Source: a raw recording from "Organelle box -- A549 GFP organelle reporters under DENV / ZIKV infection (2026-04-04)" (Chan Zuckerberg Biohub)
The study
The archive filmed live A549 human lung adenocarcinoma cells, each well carrying one GFP-tagged organelle marker, uninfected or infected with dengue or Zika virus. Imaging was in 3D on a spinning-disk confocal. For this marker there is one well per condition and 9 fields per well; fields of one well may overlap and are not independent replicates.

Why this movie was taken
It is one field of many in a systematic collection, not chosen for what it shows, and may be uneventful. Zika virus condition, well C6. Left: GFP-tagged RPL36 (ribosome marker), a maximum projection that may not span the cells' whole depth, reduced in size, gamma 0.7; the brightest parts can saturate. Right: label-free phase, one plane, reconstructed from brightfield. No channel reports which cells are infected. Five frames, at 0, 6, 12, 18 and 24 h after the first; filming began a few hours after virus was added, exact delay and dose not given. 0.352 µm per pixel. Contrast is fixed; bleaching, drift and focus are uncorrected. Cells can move, divide or detach unseen between frames.

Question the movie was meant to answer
Do the RPL36 signal and the cells' shape, number or arrangement change over 24 h in the Zika virus well, and how does this compare with the uninfected and dengue wells?

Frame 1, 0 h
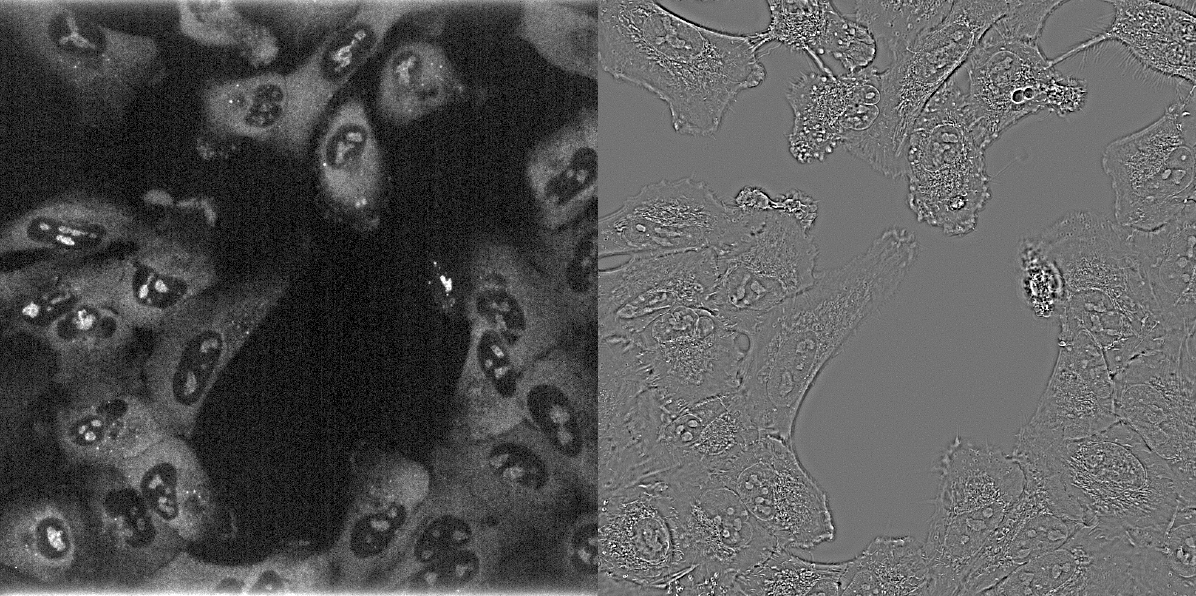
These A549 cells are building and using ribosomes, the machinery Zika virus must borrow to translate its RNA genome. RPL36 is a large-subunit protein: it is made in the cytoplasm, imported into the nucleus, assembled with rRNA in the nucleolus and exported within pre-60S particles. GFP-RPL36 shows both ends of that route here, with bright nucleoli inside a dark nucleoplasm and a diffuse cytoplasmic pool that is probably mostly ribosomal, on the ER and free. The tag reports where the protein is, not how fast it is being translated or assembled.

Zika replicates on remodelled ER membranes, and in other work it stresses the ER, alters host translation and can kill cells. The experiment asks whether such effects reach the ribosome pool or cell survival.

A few hours after virus addition, most cells look healthy: they are flat and spread, with several distinct nucleoli, around a cell-free gap into which one elongated cell extends a broad protrusion. Marker level varies between cells, probably from expression or thickness. A few cells have rounded, RPL36-poor compartments beside the nucleus, perhaps vacuoles or nuclear lobes, and scattered puncta. One shrunken, granular, very bright body at the gap edge is probably a dying cell or its remains; nothing ties it to infection.

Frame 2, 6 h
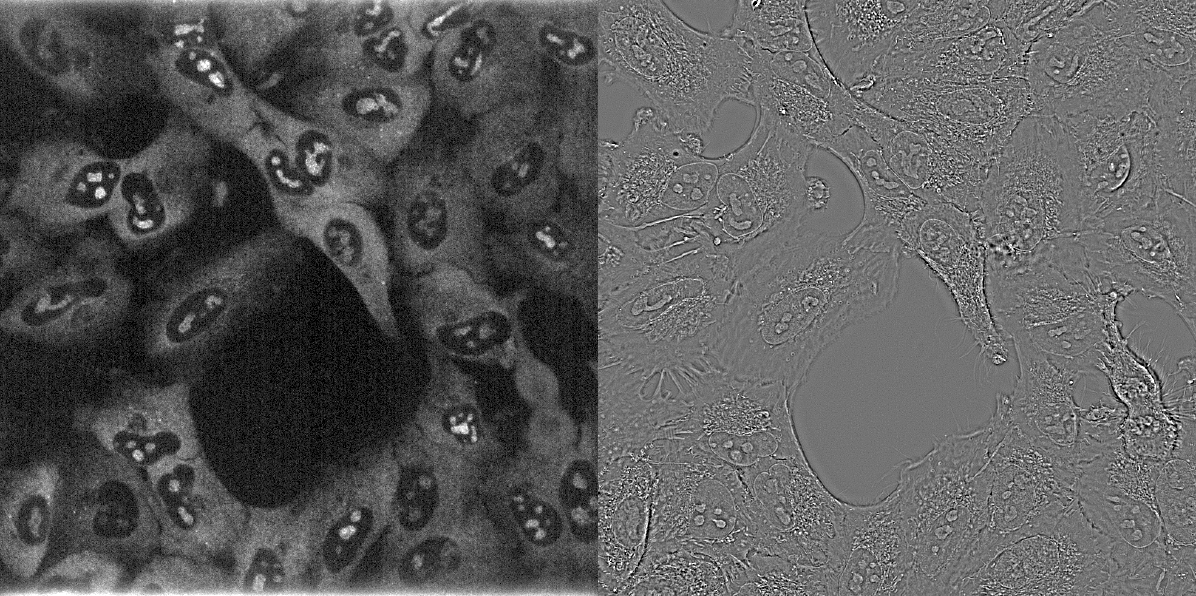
The A549 cells are migrating and spreading into the open space, as epithelial cells do when a free edge removes contact with neighbours. Cell-free area has fallen from about 27% to 12% of the field: cells now form a bridge down the gap's upper side, ending in one with a long tapered tail. The elongated cell has broadened its lamella until it meets them. More nuclei are in view, which could mean immigration, unseen divisions or some field drift.

Ribosome production looks undisturbed in most cells: RPL36 still fills bright nucleoli and an even cytoplasm. The nucleoli's varied shapes, from compact spots to branched masses, show no common shift suggesting nucleolar stress.

Several nuclei are indented or lobed, one with a lobe poor in RPL36, which slightly favours nuclear lobes over vacuoles for some earlier compartments. The dense body with bright RPL36 is gone; a small granular patch without that signal near the gap's right rim may be its remains. On the far right a narrow, dense, waisted cell borders a new opening and trails fine retraction fibres. It shows even RPL36 but no clear nucleolus, so it may be dividing, when nucleoli dissolve, or retracting from injury. None of this identifies Zika infection.

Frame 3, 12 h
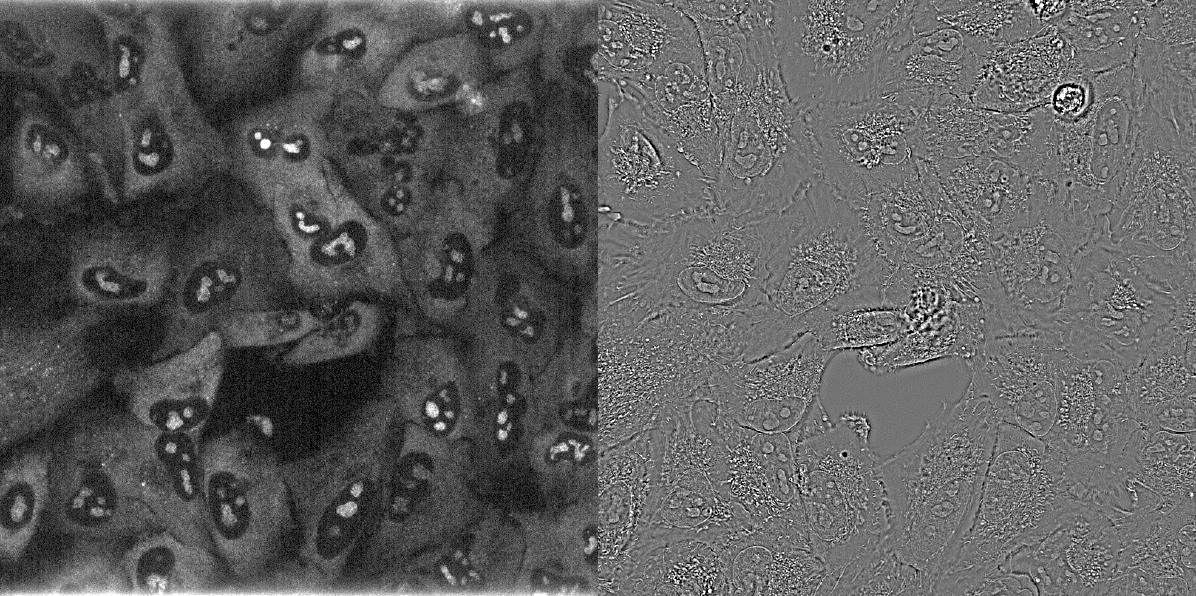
The A549 cells have nearly restored a continuous sheet by spreading and migrating. The central gap has shrunk to a small pocket, and the openings at its upper left and far right are now covered. The right-hand retraction suggested at 6 h therefore did not progress there. The bridge cells with paired and lobed nuclei have advanced into the former space and broadened.

Two small, dense cells lie together along the gap's upper edge, with compact nuclei and weak nucleolar RPL36. They could be recent daughters rebuilding nucleoli after an unseen mitosis, but granular material beside them leaves retraction or injury equally possible. A rounded, refractile body with bright puncta at the upper right is probably a dying cell or debris.

Most cells still concentrate RPL36 in nucleoli, so ribosome production shows no field-wide disruption. One upper cell contains many RPL36-poor compartments, several enclosing nucleolus-like spots, which favours a multilobed or fragmented nucleus over vacuoles. Whether Zika contributes cannot be told here.

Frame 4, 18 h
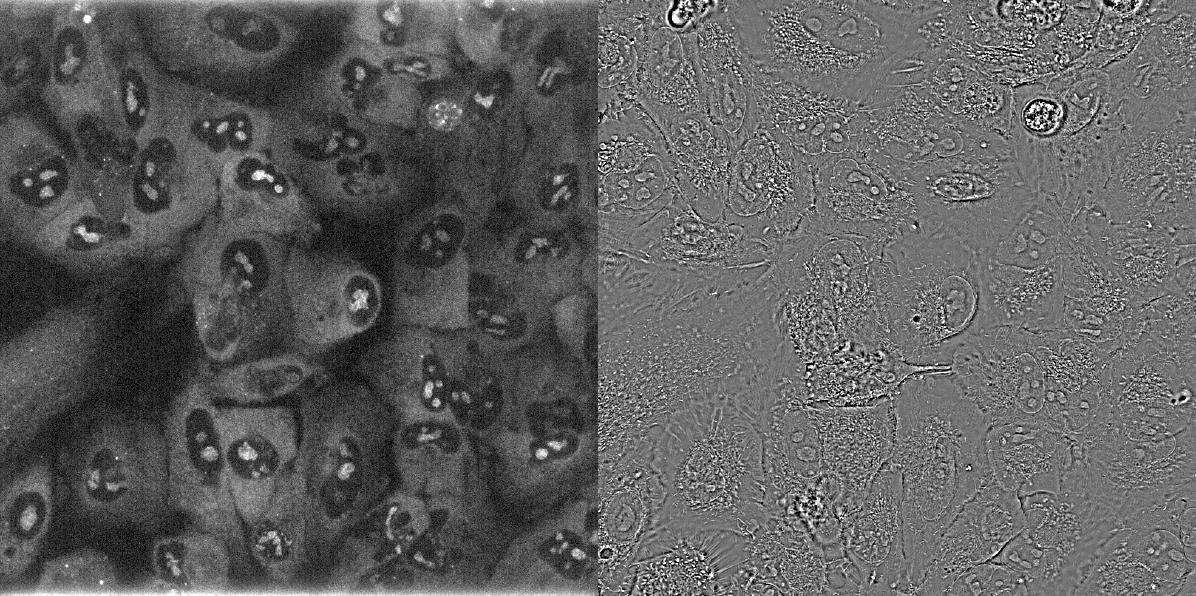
The A549 cells have all but completed the sheet: the central pocket is now reduced to narrow slits around an angular cell, whose straight edges suggest that it has spread until neighbours confined it. Nuclei have changed places extensively, so the cells are still moving within the nearly closed layer.

Two dense, granular cells near the former gap edge, probably the pair seen at 12 h, still have poorly contrasted nuclei with little nucleolar RPL36, and the lower one has a thin, retraction-like process. Daughter cells usually rebuild nucleoli within a few hours, so if these are the same cells, the recent-division reading weakens and injury or failing ribosome assembly becomes likelier.

Cell loss may also be spreading. A rounded, refractile body with RPL36 puncta persists at the upper right, about three more dense bodies are cut by the upper edge of the view, and a granular clump lies below the dense pair. These are probably dying cells or their remains, though some may have drifted in.

Elsewhere nucleoli remain bright and varied in shape, and the multilobed nuclei persist. Damage is therefore still limited to a minority of cells, and Zika's role in it is unknown.

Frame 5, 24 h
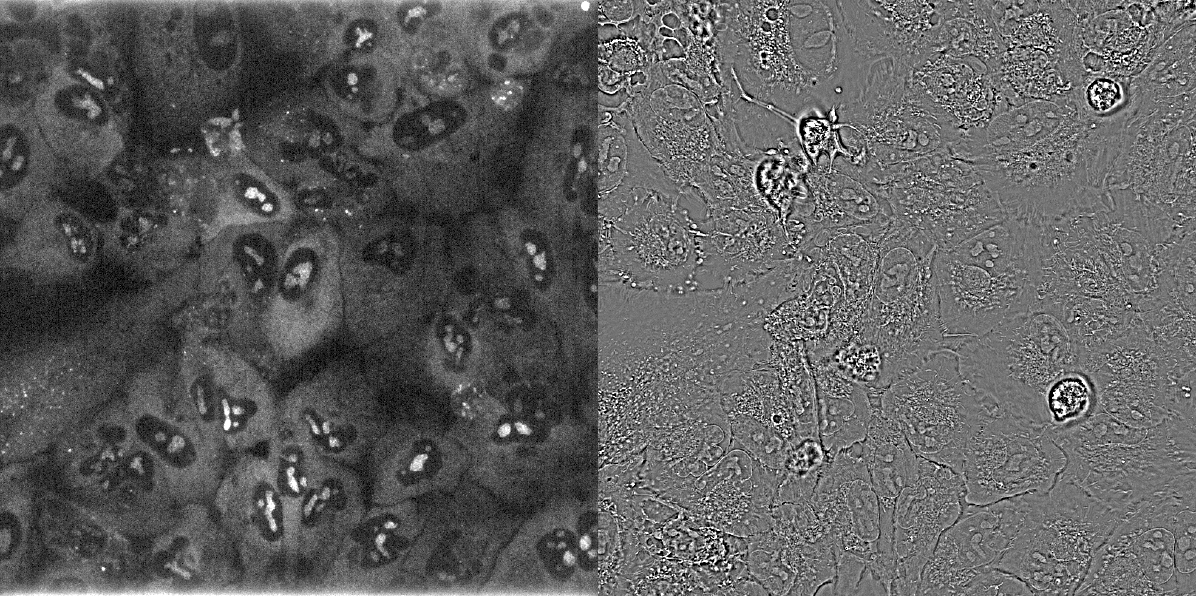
The A549 layer is now losing cells while most of its members keep making ribosomes. About six rounded or shrunken granular bodies stand out in phase, somewhat more than at 18 h. Two lie together in the upper left of the layer; one of these has irregular projections, a long thin process and clumped RPL36 without a recognisable nucleus, which fits late cell death. The rounded body at lower right is new there, but it could have drifted in or be one that moved.

The suspect pair is no longer recognisable. Granular, RPL36-poor material and small dense bodies lie nearby, favouring injury over recent division.

The large thin cell on the left carries RPL36 puncta, seen there at 12 h, fainter at 18 h and clearer now. Classical stress granules contain small ribosomal subunits [PMC3694919], so lysosomal ribosome turnover, aggregates or autofluorescence are likelier for a large-subunit protein. A large thin uninfected cell has similar puncta, so they need no virus.

Smooth, round, RPL36-poor compartments at the upper left are probably vacuoles, which Zika swells from the ER in some other cells [PMC7697661]. Vacuolated cells also appear in another Zika field and two dengue fields at this time, but not in two uninfected ones.

Survivors retain bright nucleoli and have closed the central slits. Virus-induced death fits, but crowding or phototoxicity could contribute.

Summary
A549 cells make RPL36 in the cytoplasm, assemble it into large ribosomal subunits in nucleoli and export these for translation. Zika virus must use those ribosomes, and its ER-based replication can stress or kill cells in other work. GFP-RPL36 shows where the protein is, not how fast ribosomes are made or used.

At 0 h spread cells surrounded a large gap, with one dense body carrying bright RPL36 at its edge. By 6 h they were moving into the gap; a field shift of several µm cannot be excluded. By 12 h only a pocket remained, bordered by two dense cells with weak nucleolar RPL36. At 18 h narrow slits were left, dense, granular cells persisted nearby, and several rounded bodies were present. By 24 h the slits had closed, about six rounded or shrunken bodies stood out, one with clumped RPL36 and no recognisable nucleus, and some upper-left cells were probably vacuolated. Most cells kept bright, varied nucleoli throughout, so they retained RPL36's normal nucleolar and cytoplasmic distribution while a minority deteriorated.

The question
Partly. Arrangement changes clearly: cell-free area falls from about 27% of the field to 12% at 6 h, 3% at 12 h and almost none from 18 h. This is not a Zika effect, since two uninfected fields fall from 45–54% to about 2%. More nuclei are in view than at 0 h, but migration, division and field shift cannot be separated. RPL36 shows no obvious field-wide redistribution. Its median level in cell-covered area rises by about a fifth, as in the two uninfected fields (17% and 23%), and two dengue fields change little; projection, focus and crowding affect these values. Local changes are weak nucleoli in the dense cells, clumps in dying cells and puncta in a large thin cell.

The difference from uninfected cells is damage in a minority. Strongly refractile dying bodies rise here from none at 0 and 6 h to five at 24 h by a strict measure, which misses milder ones. It finds none in the two uninfected fields from 12 h on, but some in another Zika field and two dengue fields. Vacuolated cells at 24 h follow the same split. This fits a cytopathic effect of both viruses, but there is one well per condition, the uninfected fields began sparser, and no infected cell is identified. Wild-type A549 layers kept their confluence for six days after low-dose Zika in other work [PMC7349056], so death at this time cannot be assumed viral.

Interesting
1. Indented and multilobed nuclei recur, some with lobes lacking bright RPL36 spots. They could reflect mitotic errors common in cancer lines. Zika replication compartments can bend the nucleus into a bean shape by 24 h in glioma cells [PMC8699624], but several were already present at 0 h and lobed nuclei also occur in uninfected fields. I am confident of the shapes, not the cause. Lamin, DNA and viral NS3 or dsRNA staining, scored blind against uninfected wells, would test this.

2. The large thin cell on the left shows RPL36 puncta at 12 h, fainter at 18 h and clearest at 24 h. Lysosomal ribosome turnover, protein aggregates or autofluorescence could explain them, and focus may explain the fluctuation. A large thin uninfected cell carries similar puncta from 0 h, so infection is not required. LAMP1 and rRNA co-staining, untagged controls and lysosome inhibition would separate these.

3. Smooth round compartments crowd upper-left cells at 24 h. They are probably vacuoles, with moderate confidence: they are outlined in phase and poor in RPL36, and clearer examples ring nuclei in other Zika and dengue fields but not in two uninfected ones. Overlapping cell edges could mimic some. Frequent imaging with an ER marker, a fluid-phase dye and viral antigen staining would show their origin and whether death follows.

